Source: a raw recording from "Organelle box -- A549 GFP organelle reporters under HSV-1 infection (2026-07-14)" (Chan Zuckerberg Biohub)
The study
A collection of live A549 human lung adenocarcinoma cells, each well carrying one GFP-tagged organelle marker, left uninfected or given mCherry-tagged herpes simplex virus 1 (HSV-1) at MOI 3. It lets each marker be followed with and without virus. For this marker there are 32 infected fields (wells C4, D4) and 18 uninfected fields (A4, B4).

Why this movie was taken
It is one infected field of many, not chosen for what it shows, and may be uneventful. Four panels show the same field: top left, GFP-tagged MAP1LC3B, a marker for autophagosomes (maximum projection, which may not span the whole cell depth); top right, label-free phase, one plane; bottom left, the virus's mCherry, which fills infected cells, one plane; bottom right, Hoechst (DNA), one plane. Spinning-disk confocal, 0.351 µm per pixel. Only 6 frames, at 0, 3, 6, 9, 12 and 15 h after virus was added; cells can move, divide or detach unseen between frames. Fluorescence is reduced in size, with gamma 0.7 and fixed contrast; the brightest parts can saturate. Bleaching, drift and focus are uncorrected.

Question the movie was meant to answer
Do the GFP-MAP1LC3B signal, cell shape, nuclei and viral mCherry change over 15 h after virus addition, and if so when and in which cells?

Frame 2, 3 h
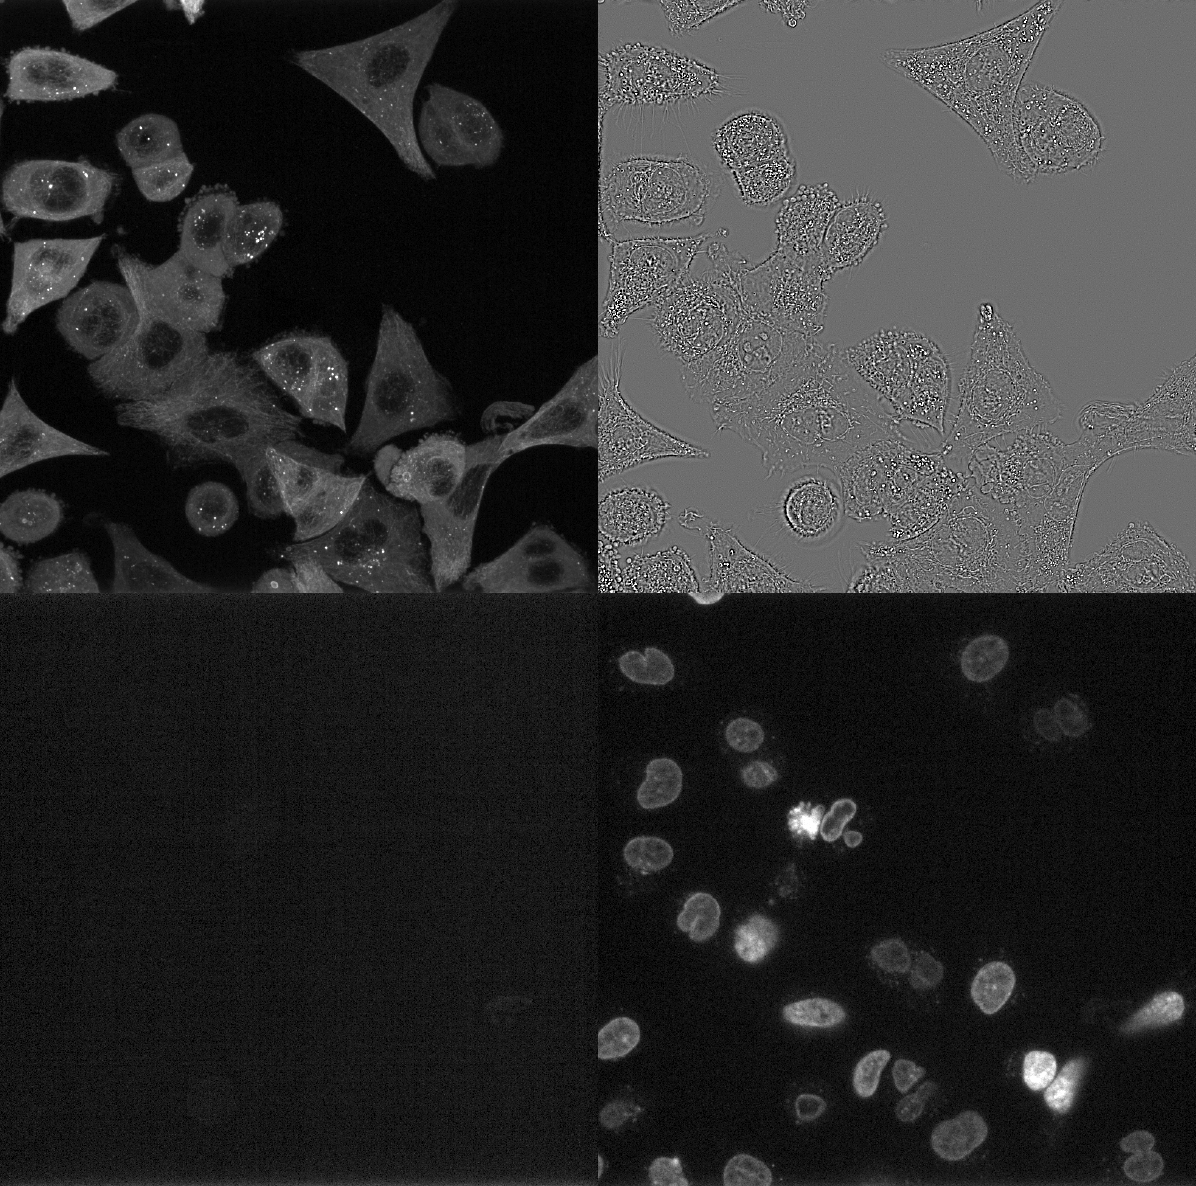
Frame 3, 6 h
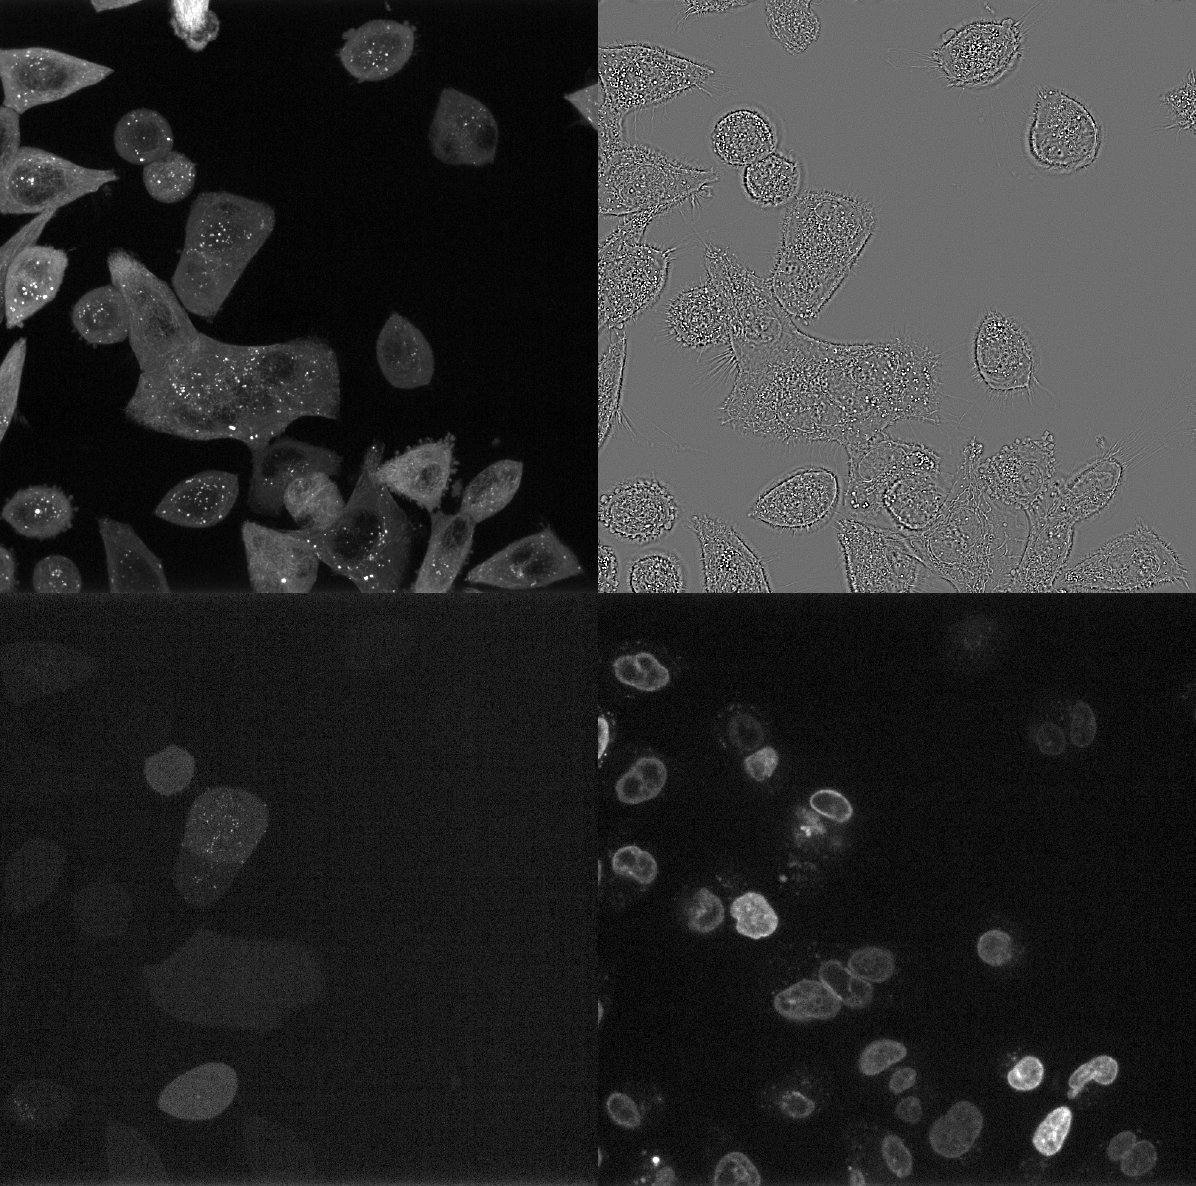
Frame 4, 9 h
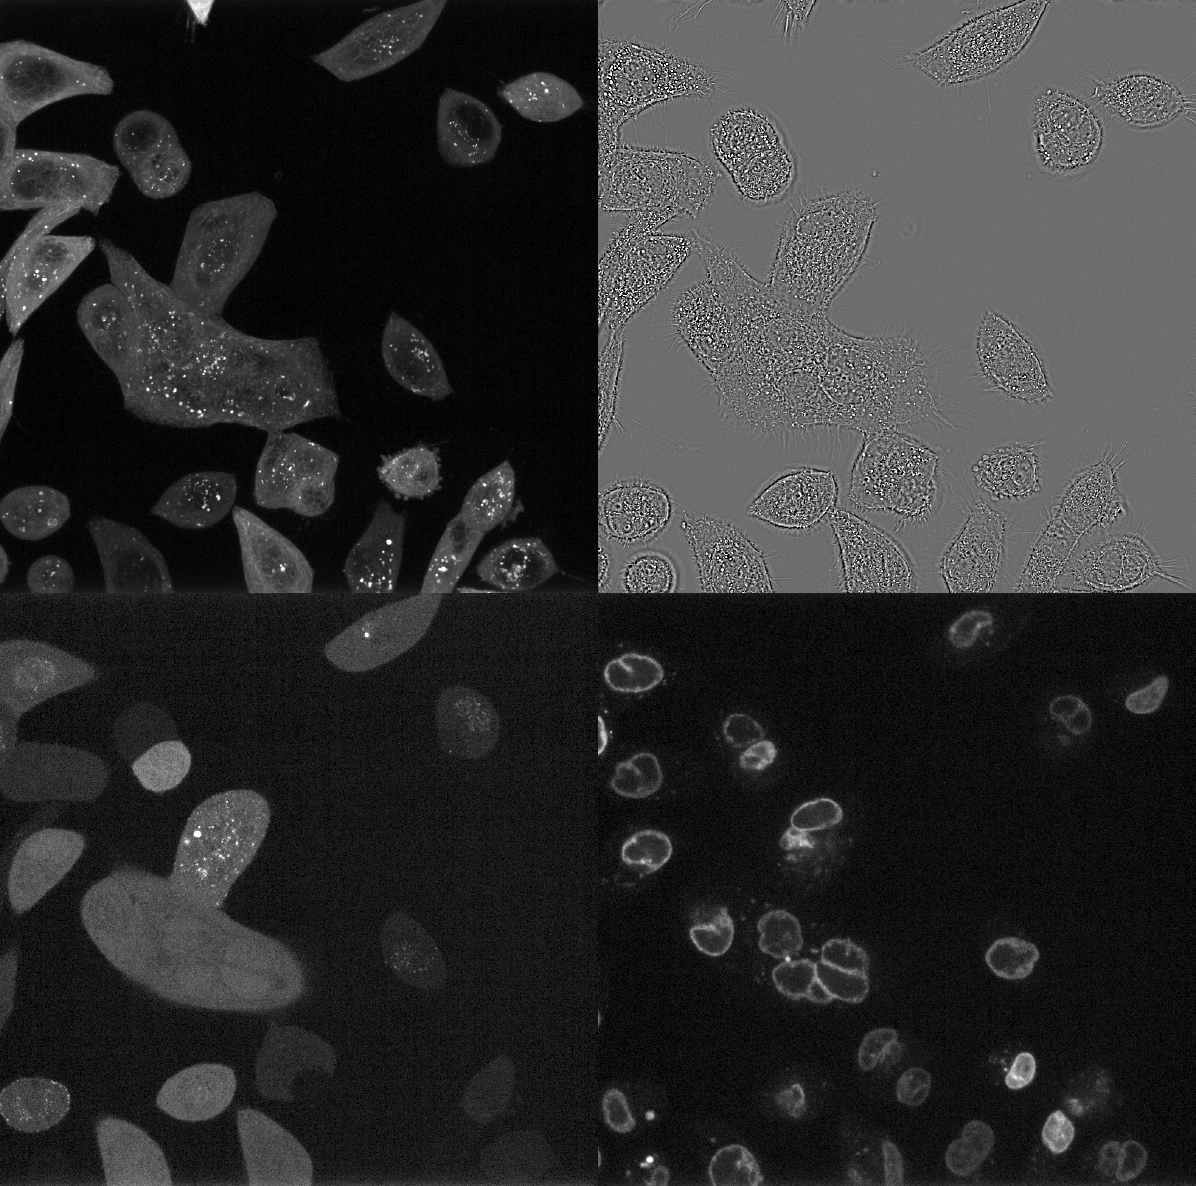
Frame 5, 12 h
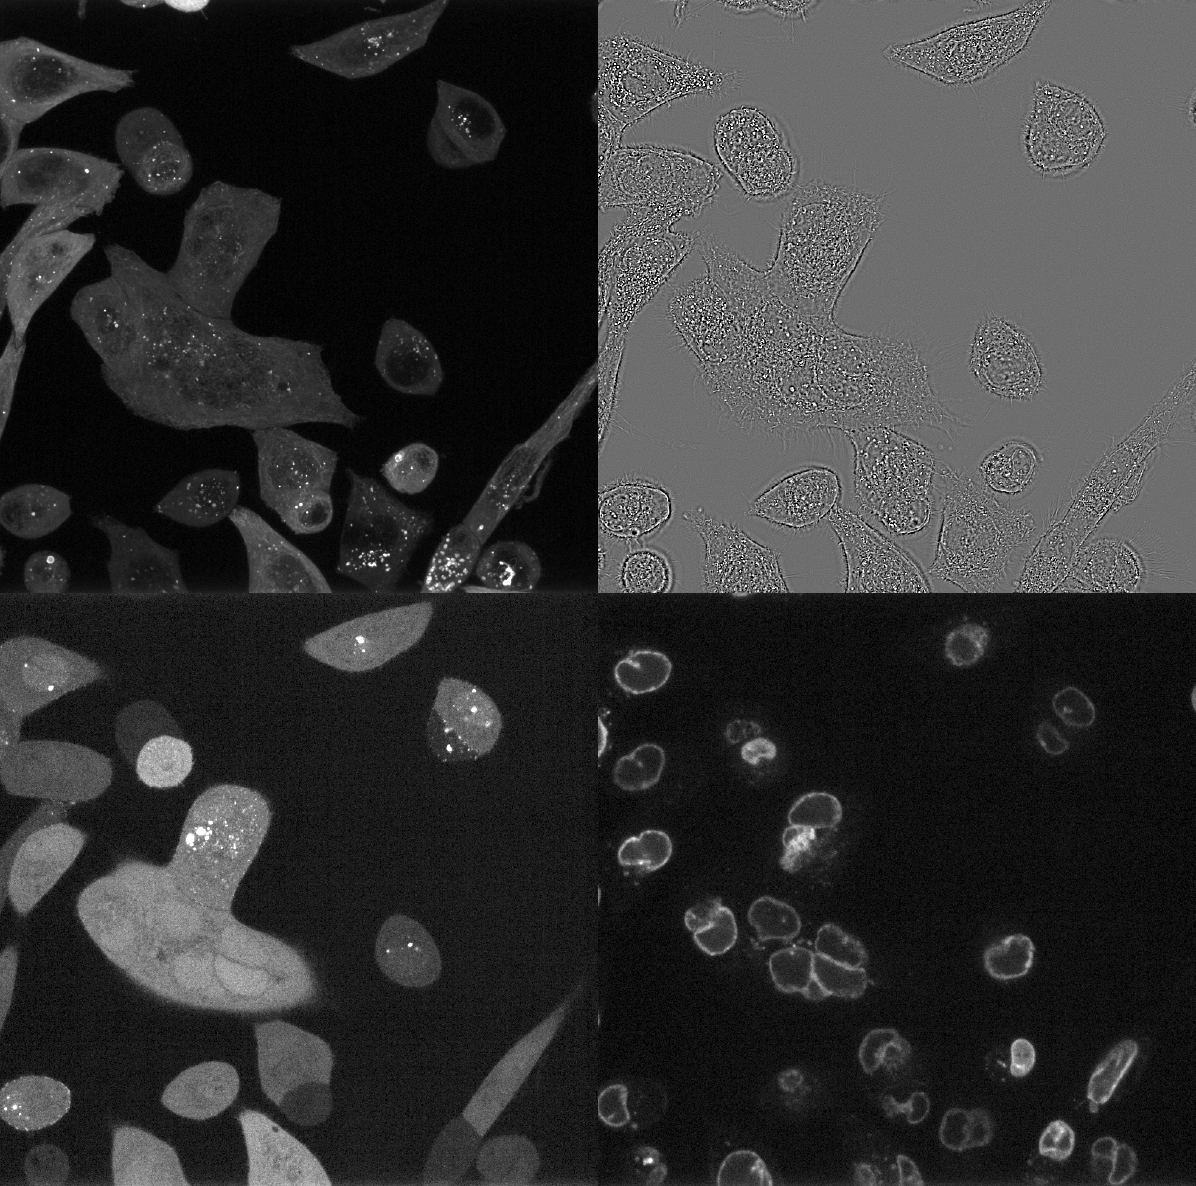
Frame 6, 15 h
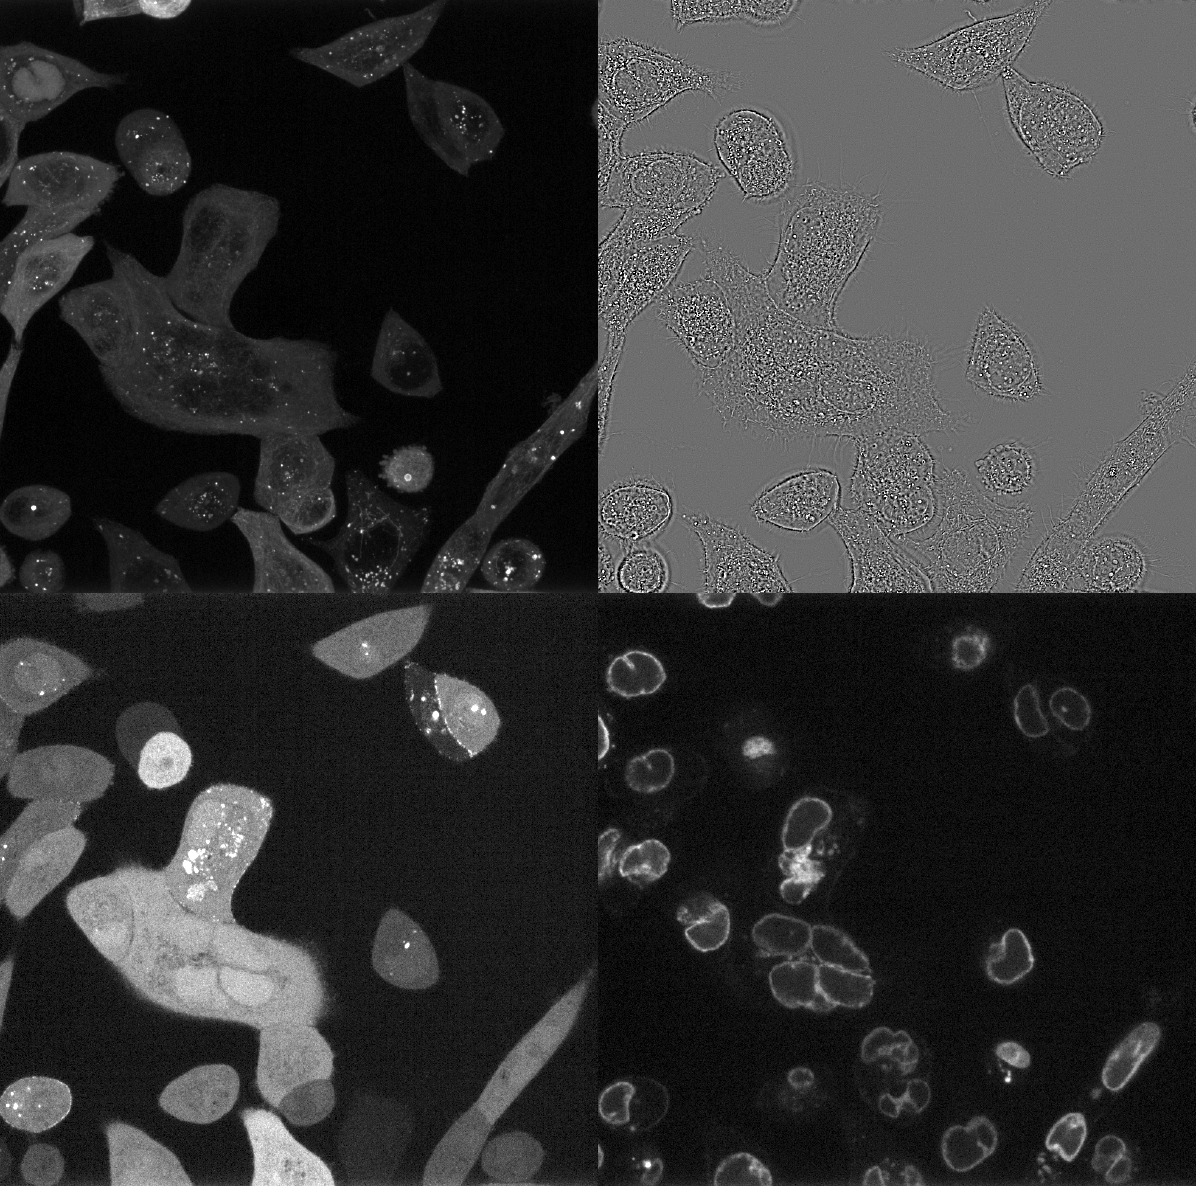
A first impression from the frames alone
Diffuse LC3B moves from nuclear exclusion to nuclear enrichment late in infection. Seen: the nucleus is darker than the cytoplasm in GFP at 12 h and brighter at 15 h (nuclear-to-cytoplasmic ratio about 0.35, then about 2, as measured in the earlier notes). The cell stays attached, keeps mCherry and has a rim-weighted Hoechst nucleus. Known: a leak would bring the two pools toward equality, not reverse them, and nuclear LC3 is normally kept in place by slow exchange and binding. Inference: the infected nucleus gains an LC3B-retaining component or loses LC3B export, perhaps through deacetylated nuclear LC3, binding in replication compartments, or changed pores. Most neighbours, including more strongly mCherry-positive ones, do not show it, so it may be a brief late state or a sub-population. The notes report a few similar cells in two other infected fields.

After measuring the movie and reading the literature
Autophagy marker floods some herpes-infected nuclei late
In four tracked herpes-infected lung cells, between frames three hours apart late in infection, a tagged autophagy protein that had been kept out of the nucleus became more concentrated there than in the rest of the cell, while most infected neighbours did not change in this way.

The tests that would settle the cause (z-stack, free GFP, G120A LC3B, pore reporter, viability dye, faster imaging) cannot be run on these movies. What follows establishes an event, not its mechanism.

LC3B labels autophagosomes as dots, but most of the tagged protein is diffuse and largely outside the nucleus: uninfected median N/C is about 0.3-0.5. The upper-left infected cell keeps this until 12 h (0.33) and reverses it at 15 h (1.93): nuclear GFP triples while cytoplasmic GFP halves. The signal matches the notched Hoechst outline, and mCherry was nuclear-weighted earlier while GFP was still excluded. Focus, overlap and bleed-through do not explain the event. Maximum projection could inflate its size, since a thick nucleus is compared with thin cytoplasm.

Four tracked cells in three infected fields and both wells show nuclear gain with cytoplasmic loss: main, C4_8 top (0.31, 1.78, 3.21), C4_8 right (0.63 to 1.65) and D4_15 long (0.51 to 1.52). Two more, D4_15 round and C4_1 b, reach 2.34 and 1.59 only because the cytoplasm dims; their measured nuclear signal is flat or lower, so they do not support movement. Against 72 segmented nuclei in the last infected frames this is a small minority. No switch was seen in two uninfected fields, where no large nucleus exceeded 1.3 (0 of 59 in the last frame); two unexamined objects did at 9 h without the size filter. An uninfected cell with equal pools and an mCherry-negative cell with nuclear-rich GFP from 0 h show that nuclear LC3B alone is not a sign of infection.

The first reader held that a leak must equalise the pools. It need not: in unperturbed COS-7 cells EGFP-LC3 rests at about 1.8 and leptomycin does not alter it (PMC2843706). Loss of anchoring or of the pore barrier might therefore suffice. By eye the fibrous cytoplasmic pattern turns smooth, and HSV-1 disperses microtubules (PMC2882321) and dilates pores (PMC6584977). Nocodazole, however, did not raise the ratio, and most hollow nuclei do not enrich. I put release plus re-partition at about 50%, a new nuclear binder at 20% and dying-cell barrier failure at 18%. Two switching cells round or shorten; only one clear switch has a later frame, and it persists.

No paper accompanies the record. The nearest work, PMC12294389, found no GFP-LC3 in HSV-1 nuclei at 6 h and showed polyclonal nuclear staining to be false. What remains new, within open literature searched, is the late switch in a few live cells.

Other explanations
1. Newly acquired nuclear LC3B binding (viral compartment component, deacetylated LC3), about 20%. For: ratios of 1.5-3.2 exceed the same cell's mCherry ratio. Against: no substructure seen; baseline nuclear affinity may already give about 1.8 (PMC2843706).

2. Dying-cell loss of compartmentation or envelope rupture, about 18%. For: late, abrupt, a minority; C4_8 right and D4_15 long round or shorten as they switch. Against: mCherry kept; the main cell's outline and Hoechst rim intact; C4_8 top, the only clear switch with a later frame, persists at least 3 h (1 of 1). Viability untested. Overlaps with the best explanation.

3. Cleavage to smaller GFP fragments, about 8%. For: smooth pattern. Against: free EGFP is about equal in COS-7; but projection could inflate a ratio, so not excluded.

4. Projection, focus, overlap or bleed-through as the whole cause, about 4%. Against: notch match, cytoplasmic fall, mCherry timing. Projection can still inflate the ratio after the switch (thick nucleus, thin cytoplasm) and hide exclusion before it (cytoplasm above the nucleus).

5. Ordinary variation. One mCherry-negative cell in C4_1 and one smooth cell in B4_2 lack exclusion statically; neither was seen to switch.

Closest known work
PMC12294389 (opened at passages), the nearest. Same: HSV-1, LC3B, nucleus. Differs: its nuclear LC3B signal is a polyclonal-antibody artefact that persists in LC3B knockout cells, and it reports no GFP-LC3 signal in infected HOG nuclei fixed at 6 h, MOI 40. That precedes the switches here (first seen at 15 or 18 h), so the two do not conflict. Left as new: the late switch in live cells.

PMC2843706 (opened at passages). Same: nuclear enrichment of diffuse EGFP-LC3 (about 1.8), slow exchange. Differs: steady state, uninfected COS-7 and HeLa, no switch.

PMC2882321 (opened at passages). ICP0 disperses microtubules; no LC3 localisation in the passages read.

PMC6584977 (opened at passages). Dilated pores and envelope impairment in HSV-1; no LC3 or soluble reporter in the passages read.

PMC4242537 (not opened). LC3 interacts with PML; a possible nuclear partner.

PMC13622259 (not opened). Nuclear GFP-LC3 interactome in trabecular cells.

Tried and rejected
- Fully automatic N/C scoring: rounded and overlapping cells, and rings touching background, gave false high values. Infected medians were already 0.8-0.9 at 6 h, with little or no mCherry, probably from rounding, so the population median is not evidence for the switch.
- Hoechst hollowing as a sufficient cause: rejected.
- mCherry bleed-through: rejected on timing.
- mCherry brightness as predictor: not formally tested; strongly positive cells often stay excluded (by eye).
- General nuclear mCherry rise: not in the 4 clear switches, but C4_1 b rose 1.44 to 1.73, which further weakens that cell.
- Loss of CRM1 export: weakened by the leptomycin result in PMC2843706.
- Integrated GFP conservation: not run; projections and image edges make it unreliable. Redistribution rests on medians.
- Filament texture: by eye only, not quantified.
- Centroid tracking failed for C4_8 mid and D4_15 long; the second was recovered in a check.
- Searches cover titles and abstracts of open papers only.

